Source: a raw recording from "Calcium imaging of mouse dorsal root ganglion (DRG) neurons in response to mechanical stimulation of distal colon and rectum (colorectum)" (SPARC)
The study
The authors map which DRG neurons, at thoracolumbar and lumbosacral levels, respond to mechanical stimuli (distension, mucosal shear) and chemical stimuli (acidic hypertonic solution, inflammatory soup) at the attached colorectum.

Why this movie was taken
It is one of many recordings, not chosen for its content, and may be uneventful. It shows an ex vivo L6 DRG, still connected to the colorectum, from a female mouse (17.5 weeks, zymosan group; the record does not explain the group). VGLUT2 sensory neurons express GCaMP6f (brighter when calcium rises); widefield. The stimulus, read from the file name, is fluid flow along the colorectal lining; onset times are not recorded. Only a small share of a ganglion's neurons serve the colon. Top: fluorescence as deposited, reduced in size. Bottom: same field, aligned, each spot's rise over its baseline relative to its surroundings (black none, white 4%), lightly smoothed; it hides field-wide changes, and focus shifts, movement or debris can light it up. Rings or crescents there when tissue shifts are probably dust. 176 frames, one in 11 of 1929, so brief events can be missed. No time stamps (complete recordings last about 30 to 35 s); scale not recorded.

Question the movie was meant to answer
Do any neurons in this ganglion change their calcium signal during mucosal shear, and if so which, where and when?

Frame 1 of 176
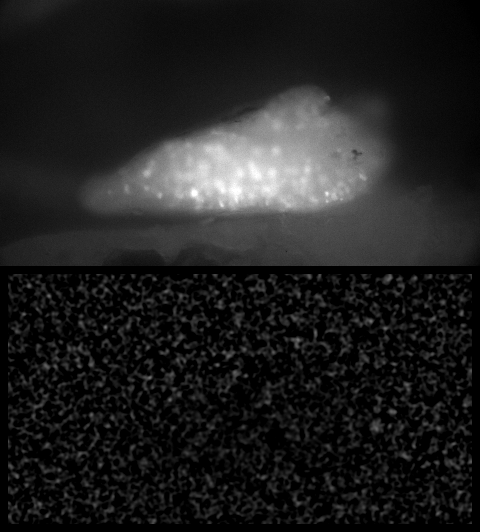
The L6 ganglion is at rest, with its sensory neurons holding steady calcium and none clearly active. Each cell body belongs to a pseudounipolar afferent, one axon branch running out to a peripheral target and the other toward the spinal cord. Most here probably serve other tissues such as skin and muscle, and only a few should reach the colorectum. Fluid flowing over the lining could deform endings in or near the mucosa and open mechanically gated channels. If that triggers spikes, known physiology predicts that they travel along the nerve and can invade the soma, where voltage-gated channels admit calcium and GCaMP6f brightens within a fraction of a second, then fades more slowly as calcium is cleared.

VGLUT2-lineage GCaMP6f lights somata packed throughout the ganglion, with small, sharp ones along its lower margin and blurred ones deeper in the tissue. A bright soma may simply hold more indicator, sit in better focus or have high resting calcium, so brightness alone does not mark a responder. The relative-change map shows fine noise inside and outside the ganglion alike; one faint patch near the ganglion's blunt end, close to dark debris, is too weak to call a cell. A responder should appear as a soma-sized rise that stays on one neuron.

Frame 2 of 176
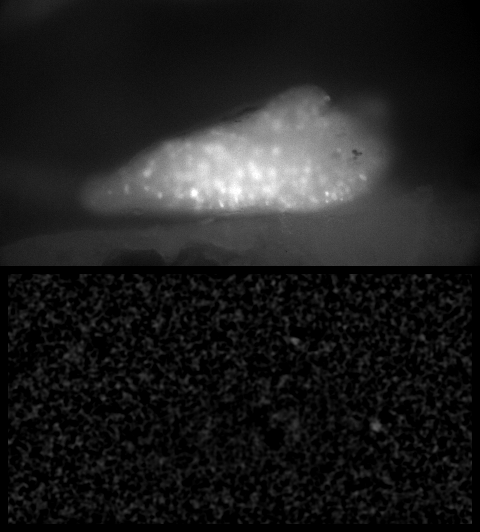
The ganglion's sensory neurons remain essentially at rest over this interval of roughly a fifth of a second, with no soma making the abrupt calcium rise expected of a spiking afferent. The somata along the lower margin and those deeper in the ganglion keep their GCaMP6f levels, and the noise in the relative-change map has simply become lower.

The faint patch at the blunt end has stayed in place and now stands out more clearly, so it is less likely to be random noise than I first suggested. A neuron with slightly raised calcium could produce it, but no distinct soma brightens there in the fluorescence, and the nearby debris or slight tissue movement could too. A second weak spot lies just beyond the upper lobe, where no labelled neurons are evident, making debris or movement more plausible than neuronal calcium. Neither counts yet as a response to shear, whose onset is unknown.

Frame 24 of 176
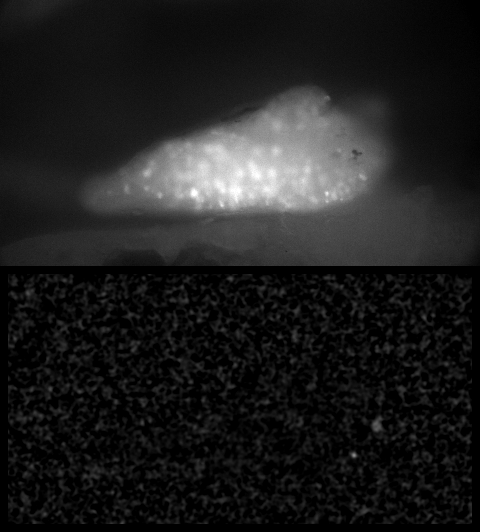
Most L6 neurons stay at resting calcium over these roughly four seconds, but one small neuron at the lower margin of the blunt end brightens late, probably because a few spikes admit calcium to its soma. Its fluorescence climbs by about 5% relative to its surroundings over roughly 0.9 s, peaks just before the end and stays on one compact, soma-sized site. The change is too slight to see by eye in the raw fluorescence. A small shift of a sharply focused cell fits poorly, because the tissue is almost motionless at this stage and other sharp somata, including its neighbours in that row, keep their signal to within about 1%. The gradual climb suggests several spikes rather than one.

The patch near the debris faded and then returned at the same site. Intermittent calcium entry into a deeper, blurred neuron could do that, but so could repeated slight movement, and still no distinct soma appears there. A mid-ganglion spot flickered on and off where the map had earlier been dark, which favours focus, dust or movement over a calcium transient. Without an onset time, none can be tied to shear.

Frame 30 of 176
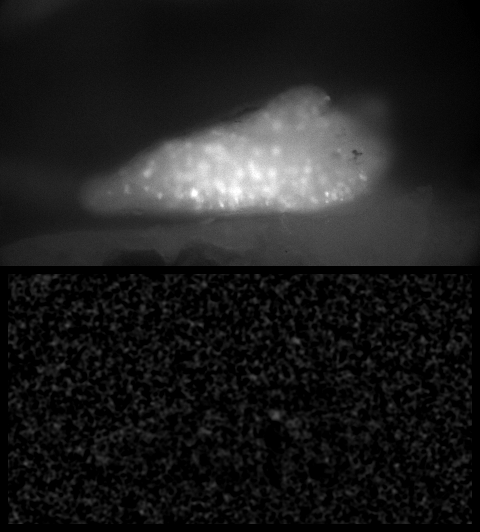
The small neuron at the lower margin of the blunt end returns to baseline within about half a second of this interval, as expected when spiking stops and the soma clears a small calcium load. GCaMP6f can follow such a decline: in this kind of ganglion preparation it separates single spikes at up to about 4 Hz (PMC6513768). Neither the sharpness of the ganglion's somata nor the tissue's position changes as the signal falls, so a cell slipping back into its former focus is less likely than the end of a brief calcium transient. The patch near the debris also fades, more slowly, so neither site shows sustained firing.

As these fade, a weak spot appears in mid-ganglion, peaks and starts to dim within roughly half a second. It overlies a blurred soma, so a brief calcium rise in that neuron is possible. However, a darker area forms beside it, and the spot beyond the upper lobe, where no neurons are evident, strengthens at about the same time. Together these favour a small tissue shift or drifting dust. Flow in the colorectum could tug on the attached preparation, but that is a guess; no shear response is established.

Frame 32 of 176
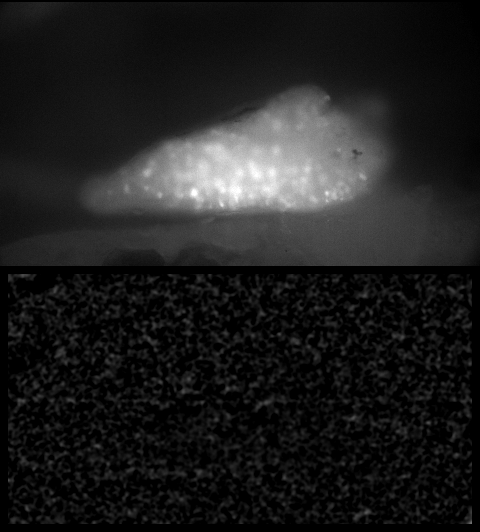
No neuron shows a convincing calcium response over this interval of about 0.4 s; the ganglion's afferents stay close to rest. The weak mid-ganglion spot is essentially gone by the next sampled frame, and what follows is a faint streak slightly to one side of it. A calcium transient should stay on its own soma and fade there, so this weakens the case for a spike-driven rise. The earlier candidate among the small, sharp somata at the lower margin does not return either.

The latest change looks mechanical. A dark patch opens over the blurred material far from the ganglion, faint horizontal banding crosses the map inside and outside the neuronal tissue, and a thin dark strip appears along the image edge, as if the picture had been shifted. The preparation probably moved slightly. Fluid flow tugging on the attached colorectum could cause that, but so could bath or stage movement, so it does not mark stimulus onset.

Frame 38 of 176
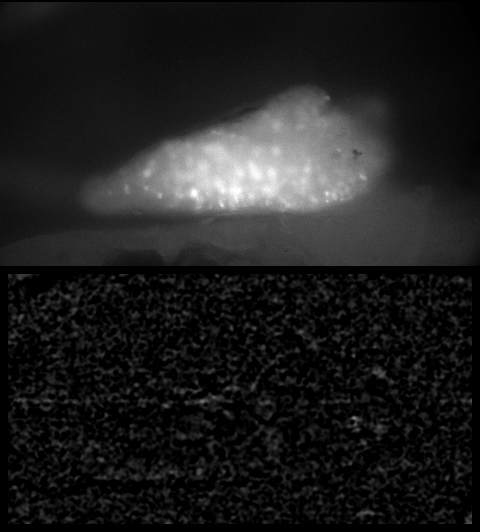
The ganglion's afferents stay near resting calcium for roughly another second, and the signal that builds is better explained by slight displacement of the tissue. In the relative-change map, a thin line strengthens gradually along the ganglion's upper margin and curves toward the upper lobe, with a weaker band near its lower margin. Spiking in individual neurons should brighten rounded somata rather than trace the ganglion's outline.

At the blunt end, a broken crescent appears early at the dark debris and persists. This makes the earlier patch there more likely to be debris or tissue movement than a deeper neuron. The spot beyond the upper lobe fades away, while a separate faint patch forms over the dim, defocused tissue next to the blunt end, and a horizontal streak extends outside the ganglion, where no labelled somata are evident.

Late on, a faint ring and a patch appear in mid-ganglion, the patch near a blurred soma. A small calcium rise is possible there, but both barely exceed the noise. The displacement could come from flow pulling on the preparation, but that remains a guess.

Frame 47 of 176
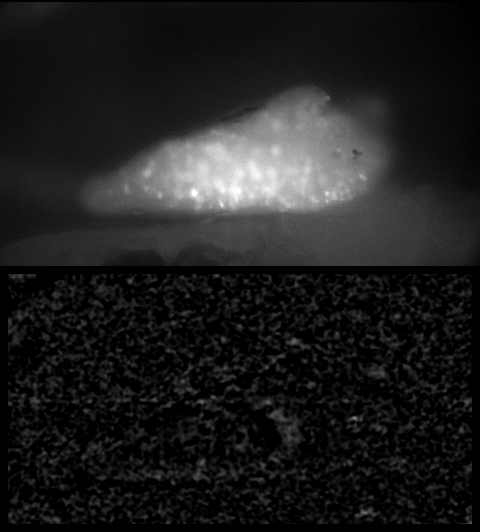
No neuron gives a convincing calcium response over roughly 1.7 s, and the strongest change fits movement better than afferent firing. The mid-ganglion patch fades gradually, then a broad crescent appears between the last two sampled frames with a dark patch against its inner side. It spans several somata, whereas calcium entering one spiking neuron should fill one rounded cell body without dimming its neighbours. A small tissue shift, or dust left displaced by the alignment, would produce such a bright-dark pair, so the small calcium rise I allowed there earlier now looks less likely.

At the blunt end, the crescent coincides with the dark debris and keeps changing shape, supporting a debris origin. The patch beside it strengthens briefly and then fades, without a distinct soma brightening in the fluorescence. Near one of the brightest small somata at the lower margin, a weak spot appears late; slight calcium entry is possible, but so bright a cell would also register a tiny displacement. No response to shear is established.

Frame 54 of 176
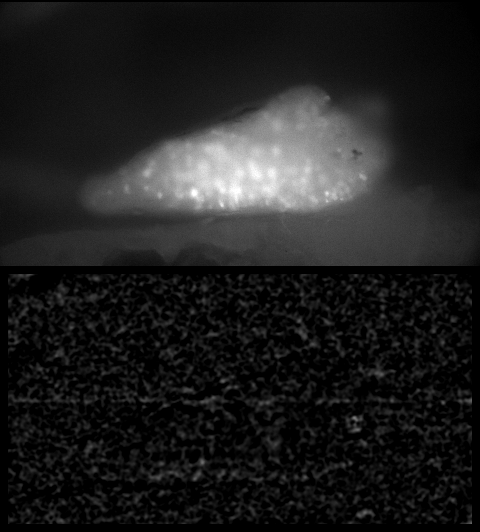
The L6 afferents stay near resting calcium for roughly another 1.3 s, and the mid-ganglion change reverses as a tissue shift would. The crescent and the dark patch against its inner side hold briefly, then fade together within about half a second. A soma clearing calcium would dim alone, so this paired loss supports displacement or dust rather than recovery from firing. A faint patch returns there at the end, barely above the noise.

The weak spot beside the bright small soma at the lower margin persists, now within a low band along that edge. Sustained low-rate firing could keep calcium slightly raised, but the spot sits to one side of the soma, which is saturated in the raw fluorescence and so cannot show a small rise of its own. Its brightness here, about 3% above the first seconds, is no larger than the gains and losses that other sharp somata show since the tissue shifted, so displacement remains likelier. At the blunt end, the signal becomes a broken ring around the dark debris, further weakening the case for a neuron there. A horizontal line runs beyond the ganglion and cannot be neuronal. No shear response is established.

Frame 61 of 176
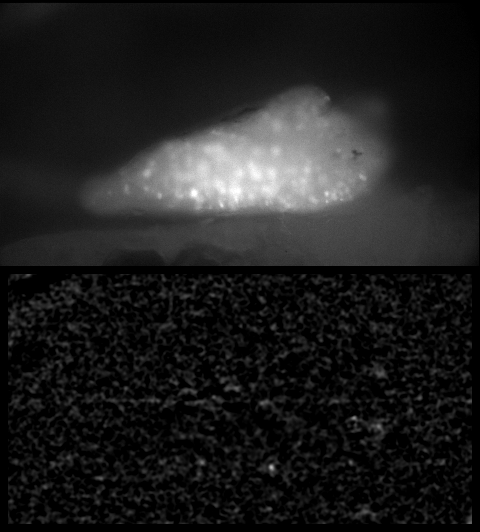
One small afferent along the middle of the lower margin is now admitting calcium, the strongest rise so far. In the relative-change map, a compact, soma-sized spot is barely visible at first, then strengthens on the same site over the last few sampled frames, roughly 0.4 s, and is still brightest at the end. Its raw fluorescence has by then gained about 5% over its surroundings. A short burst of spikes invading the soma would open voltage-gated channels and raise GCaMP6f in this stepwise way. The low band along that margin fades as the spot grows, no dark partner forms beside it, and no other resolved soma brightens with it. The image does jitter by about a fifth of a pixel late in the rise, but a shift or focus change able to brighten one cell this much should also alter its sharp neighbours, so neither is a likely cause.

Elsewhere, the mid-ganglion patch swells diffusely and fades, and a patch beside the debris returns; neither resolves into a soma. Whether the afferent serves the colorectum or responds to shear is unknown; a slower decay on the same cell would strengthen the case for calcium.

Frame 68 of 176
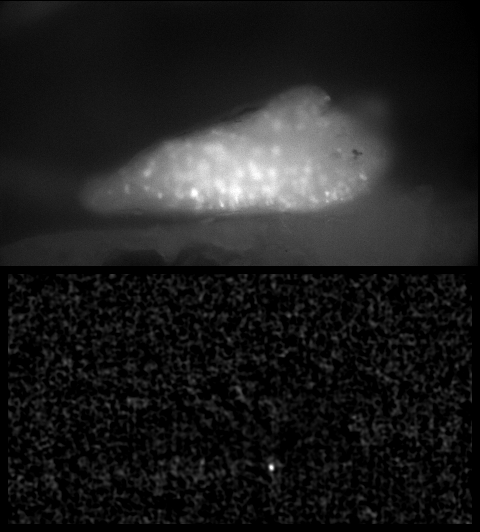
The small afferent at the middle of the lower margin keeps its calcium raised, which makes it the clearest neuronal response in this ganglion. Its soma-sized spot strengthens over the first few sampled frames and then holds on the same site for most of about 1.3 s. Meanwhile the lines along the upper margin and the debris signal fade almost to noise. Tissue displacement should have weakened the spot along with them, and no other resolved soma changes by more than about 1%, so calcium entry fits much better than a focus change.

A single brief burst would probably have begun to decay by now, so continued spikes are likely reopening voltage-gated channels about as fast as the soma clears calcium. The spot reaches the top of the display scale because the rise is larger than that scale: in the raw fluorescence the soma stands about 8% above its surroundings, compared with before.

Neighbouring somata stay at rest, as expected if few afferents serve the colorectum. Sustained flow could drive such firing, but spontaneous activity remains possible without an onset time.

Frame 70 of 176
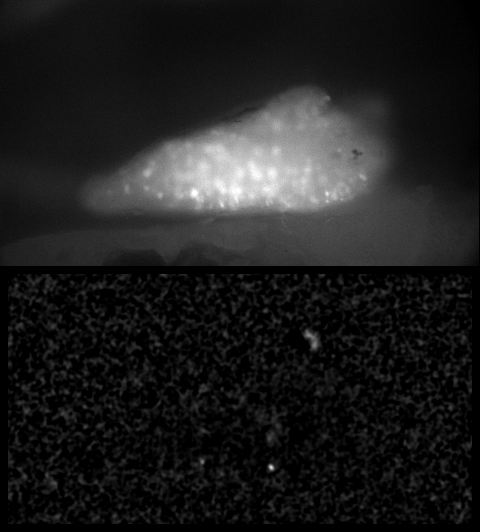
The small afferent at the middle of the lower margin still holds raised calcium, but its signal slips a little over this interval of roughly 0.4 s. Its spot stays on the same site, remaining bright at first and then looking slightly smaller and dimmer in the last sampled frame. Slower spiking would let clearance overtake calcium entry. However, the small somata at the blunt end change sharpness at about the same time, so a slight focus shift could also dim it, and one sampled frame cannot establish a decay.

The strongest new signal is probably not neuronal. A crescent builds just beyond the upper lobe, where no labelled somata are evident, and the area beside it darkens, as expected for displaced dust or tissue.

Two weaker sites stay only possible. A faint patch overlies a blurred soma deeper than the active afferent, and a small spot sits beside the bright soma on the lower margin, where displacement was suspected before. Neither yet shows a second neuron joining in.

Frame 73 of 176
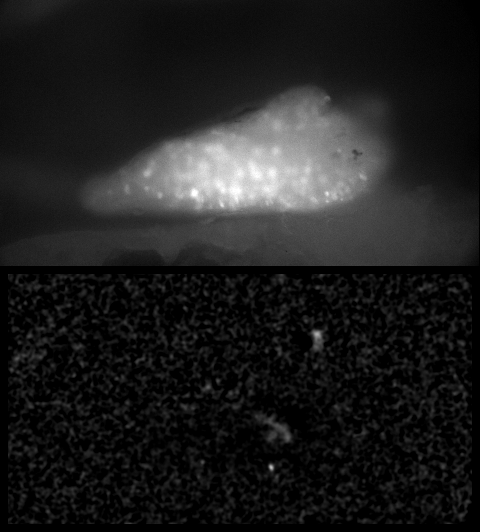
The small afferent at the middle of the lower margin still holds raised calcium, and its signal declines only slightly over roughly half a second. Its compact spot keeps its site in every sampled frame and ends somewhat dimmer and narrower, without the dark partner that marks displacement elsewhere. Clearance (pumps and mitochondrial uptake in sensory neurons generally) is probably just outpacing calcium entry as spiking slows. The tissue is moving at the same time, so some of the dimming may be a focus change.

The deeper patch I left as a possible second neuron now looks like displacement: it spreads into an oblique band across several blurred somata, and a dark area opens along its far side. The crescent beyond the upper lobe shifts slightly, weakens and recovers beside its own dark patch, which is too erratic for calcium clearance. The spot beside the bright lower-margin soma sinks to near noise, so no second neuron has joined.

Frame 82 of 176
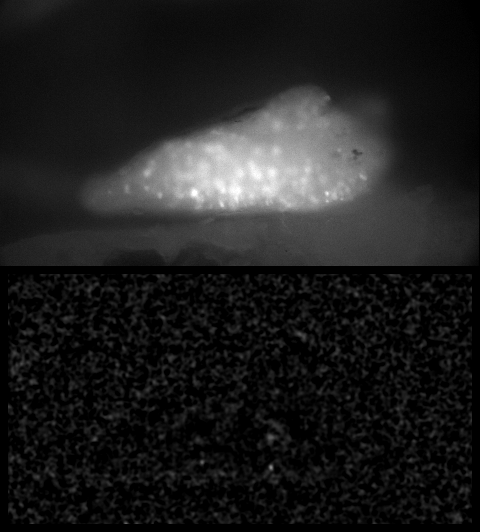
The small afferent at the middle of the lower margin is slowly returning toward resting calcium but has not reached it after roughly another 1.6 s. Its spot stays on the same soma and dims gradually while the larger neighbouring signals change much more. That gradual fall, following a quicker rise, is the course I said would favour calcium. Continued sparse spiking, or slow clearance from the soma, could stretch it out. One caution is that a faint band returns along the lower margin as the spot dims, the reverse of what happened as it grew, so movement or focus may contribute to both changes.

The tissue displacement is easing. The crescent beyond the upper lobe and its dark partner disappear together, and the oblique band contracts and fades without settling on one soma. The weak spot beside the bright lower-margin soma persists barely above noise. No second neuron has clearly joined, and the link to shear remains unproven.

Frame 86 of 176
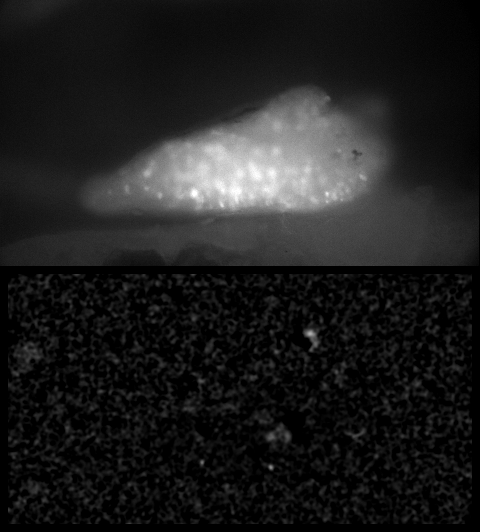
The small afferent at the middle of the lower margin stays slightly above resting calcium over roughly 0.7 s, with little further decline. Its spot keeps its site while the faint band along that margin fades. The spot does not regain strength as the band goes, so the two are not simply mirroring each other, which eases the caution I raised last time. Sparse spiking or slow clearance could sustain this residual signal.

The spot beside the bright lower-margin soma becomes a little more distinct and stays compact. A second afferent admitting a little calcium is possible, but the spot remains off-centre from that soma, so displacement is still a serious alternative.

Movement has resumed: the signal beyond the upper lobe returns and strengthens, an arc forms near the debris, and a diffuse patch lights the background far from the ganglion, where there are no neurons. The mid-ganglion patch broadens into two lobes beside a dark area, so it too is more likely displacement than firing.

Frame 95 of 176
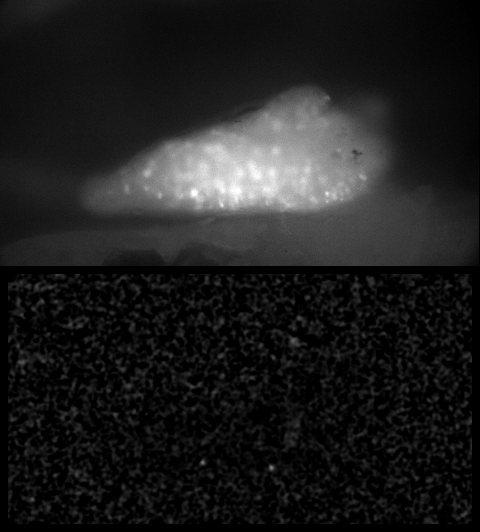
The small afferent at the middle of the lower margin still holds slightly raised calcium after roughly another 1.7 s, so its slow return toward rest has stalled. Its compact spot stays on the same site at nearly constant strength while the movement signals collapse around it, so those displacements are not driving it. Sparse, continuing spikes could balance calcium clearance, but a lasting slight focus change in a sharp soma could also leave such a plateau.

The spot beside the bright lower-margin soma persists just as steadily, which makes a second weakly active afferent, perhaps a small neighbour hidden in that soma's glare, somewhat more plausible. It remains off-centre, however, and a residual offset of so bright a cell would also last.

The signal beyond the upper lobe fades, then returns faintly at a shifted position. The mid-ganglion patch spreads into a wedge, contracts and nearly disappears, without settling on one soma. Neither behaves like a firing neuron, and no shear response is established.

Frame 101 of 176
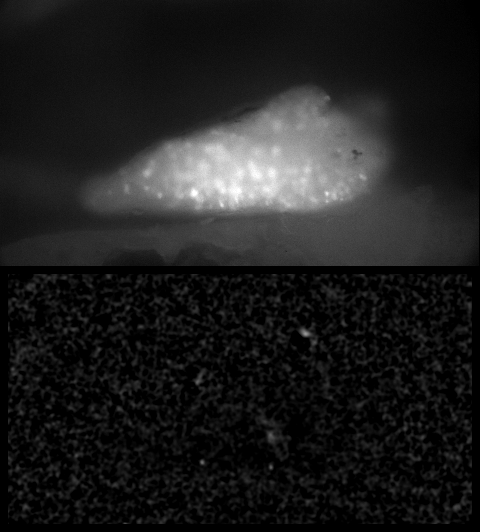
The small afferent at the middle of the lower margin holds its slightly raised calcium for most of about 1.1 s, then dips toward rest. Its spot stays on the same site but shrinks and dims over the last two sampled frames, which fits clearance overtaking sparse calcium entry. A mid-ganglion patch brightens close by at the same time, however, so movement or the altered surroundings could also dim it.

That patch is better explained by tissue or dust moving back and forth than by a neuron. It first lies beside a dark area, vanishes, then returns with bright and dark sides exchanged. It now partly overlies a blurred soma, but calcium entry would not swap sides. The signal beyond the upper lobe fades and returns, shifted, almost in step, suggesting a shared movement.

The spot beside the bright lower-margin soma barely changes throughout; weak tonic activity or a fixed offset remains possible. No response to shear is established.

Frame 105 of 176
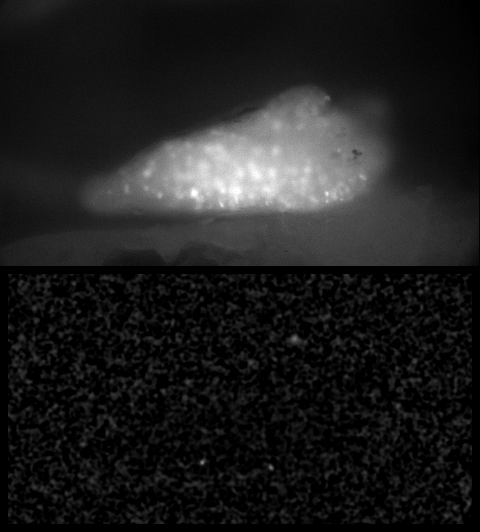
The small afferent at the middle of the lower margin still holds raised calcium over roughly 0.7 s, at about half its peak, so its soma has not returned to rest. Its spot is weakest at first, then regains strength on the same site as the mid-ganglion patch and its dark side fade. In the raw fluorescence the soma simply stays about 4% above its surroundings, without a clear recovery. The apparent rebound was therefore more likely caused by that nearby movement signal than by renewed spiking, and nothing suggests a second burst.

The spot beside the bright lower-margin soma stays nearly steady, which still suits weak tonic calcium entry or a fixed offset. The signal beyond the upper lobe vanishes and then returns at a shifted place, as moving dust would. No other neuron joins in, and no link to shear can be drawn.

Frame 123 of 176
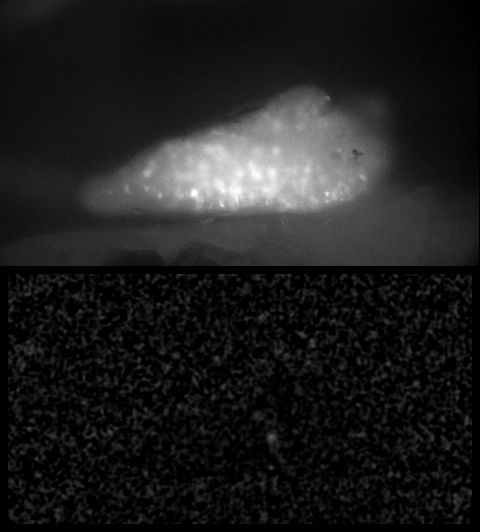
The small afferent at the middle of the lower margin goes on clearing calcium slowly over roughly 3.3 s, but it has not reached rest. In the raw fluorescence its soma drops from about 4% to about 3% above its surroundings, still over a third of its peak, while its spot in the relative-change map weakens with small fluctuations and ends close to noise. Sparse spiking giving way to clearance would allow so gradual a fall. The spot beside the bright lower-margin soma also fades, and a few small somata at the blunt end look slightly softer, so a slight focus change may add to the dimming.

A patch over a blurred mid-ganglion soma, deeper than that afferent, rises, becomes ring-like, nearly vanishes, then returns. The spot beyond the upper lobe, outside the ganglion, is absent at first, appears as the patch vanishes and is gone again when it returns. Neurons have no reason to alternate with a spot where there are no cells, so shared dust or movement is the better explanation. No shear response is established.

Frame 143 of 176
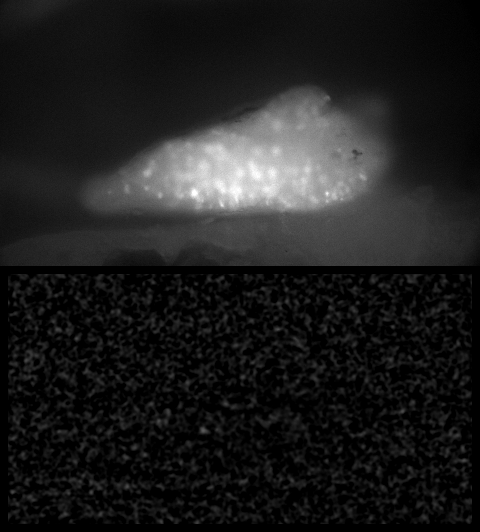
The small afferent at the middle of the lower margin is nearing its resting signal over roughly 3.7 s without quite reaching it. Its spot shows faintly early on, then sinks close to the map's noise, but averaged raw fluorescence still puts the soma about 2% above its surroundings, roughly a quarter of its peak. The small somata look crisper again by the end, yet its signal does not rebound, so focus softening is an incomplete explanation. Slow calcium clearance after sparse spiking fits somewhat better, although a focus contribution cannot be excluded.

The spot beside the bright lower-margin soma flares once more for about a second and then disappears, earlier than the afferent's own tail ends, so the two do not share one time course. The patch over the blurred mid-ganglion soma persists weakly, disappears, returns at the same site and is lost again, each late change taking about 0.6 s or less. It continues to alternate with the spot outside the ganglion, which favours slight movement or dust over renewed calcium entry. A dim speck elsewhere in mid-ganglion at the end barely exceeds noise. No established link to shear emerges.

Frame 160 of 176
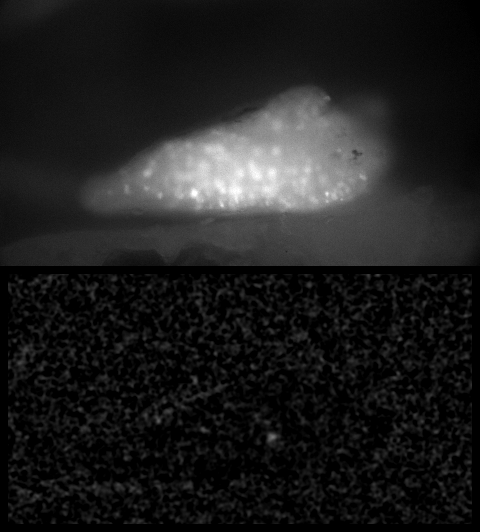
The L6 afferents stay near resting calcium for roughly 3.1 s, apart from one late, doubtful change in mid-ganglion. A compact spot about the size of a soma appears there within the last half second or so, over a blurred cell body, at the same site where the earlier patch kept coming and going. A few spikes could admit calcium that quickly. However, a dark patch with a brighter rim opened at that place about 1.6 s earlier and then vanished, and the spot outside the ganglion beyond the upper lobe fades almost exactly as this one appears. A resting neuron has no reason to dim before firing, or to take turns with a spot where there are no cells, so dust or slight movement is much more likely.

The tissue does seem to have moved a little: a faint line builds along the ganglion's upper margin and persists, tracing its outline rather than any cell. The small afferent at the middle of the lower margin keeps only a faint residue, one to two percent above its surroundings, with no second bout of activity. The dim speck seen last time lingers near noise. No link to shear can be drawn.

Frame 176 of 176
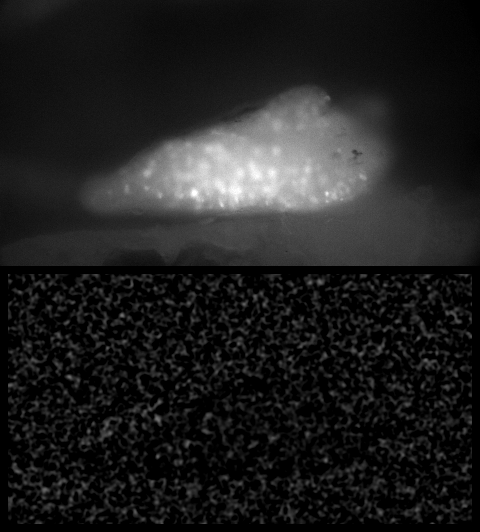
The ganglion ends close to rest, while the mid-ganglion spot persists at one site before fading over roughly 2.9 s. It weakens, recovers about 1.5 s into the interval, then sinks toward noise. Two small bouts of calcium entry into one blurred neuron could do this, but the spot beyond the upper lobe, outside the ganglion, strengthens as this one weakens and drops to its lowest as this one peaks. The pair behaves like one moving source of dust or tissue shift, not like a firing neuron. No soma visibly brightens in the fluorescence there, the line along the upper margin lingers, and dark debris at the blunt end changes its outline, all consistent with slight displacement. The last frame's stronger noise covers the whole field and is not neuronal.

The small afferent at the middle of the lower margin is almost back at rest, about 1% above its surroundings. Its single rise and slow fall remains the best evidence for a neuronal response here, with the brief early rise in one blunt-end soma as the second. Whether shear drove either, or they fired spontaneously, cannot be decided without an onset time.

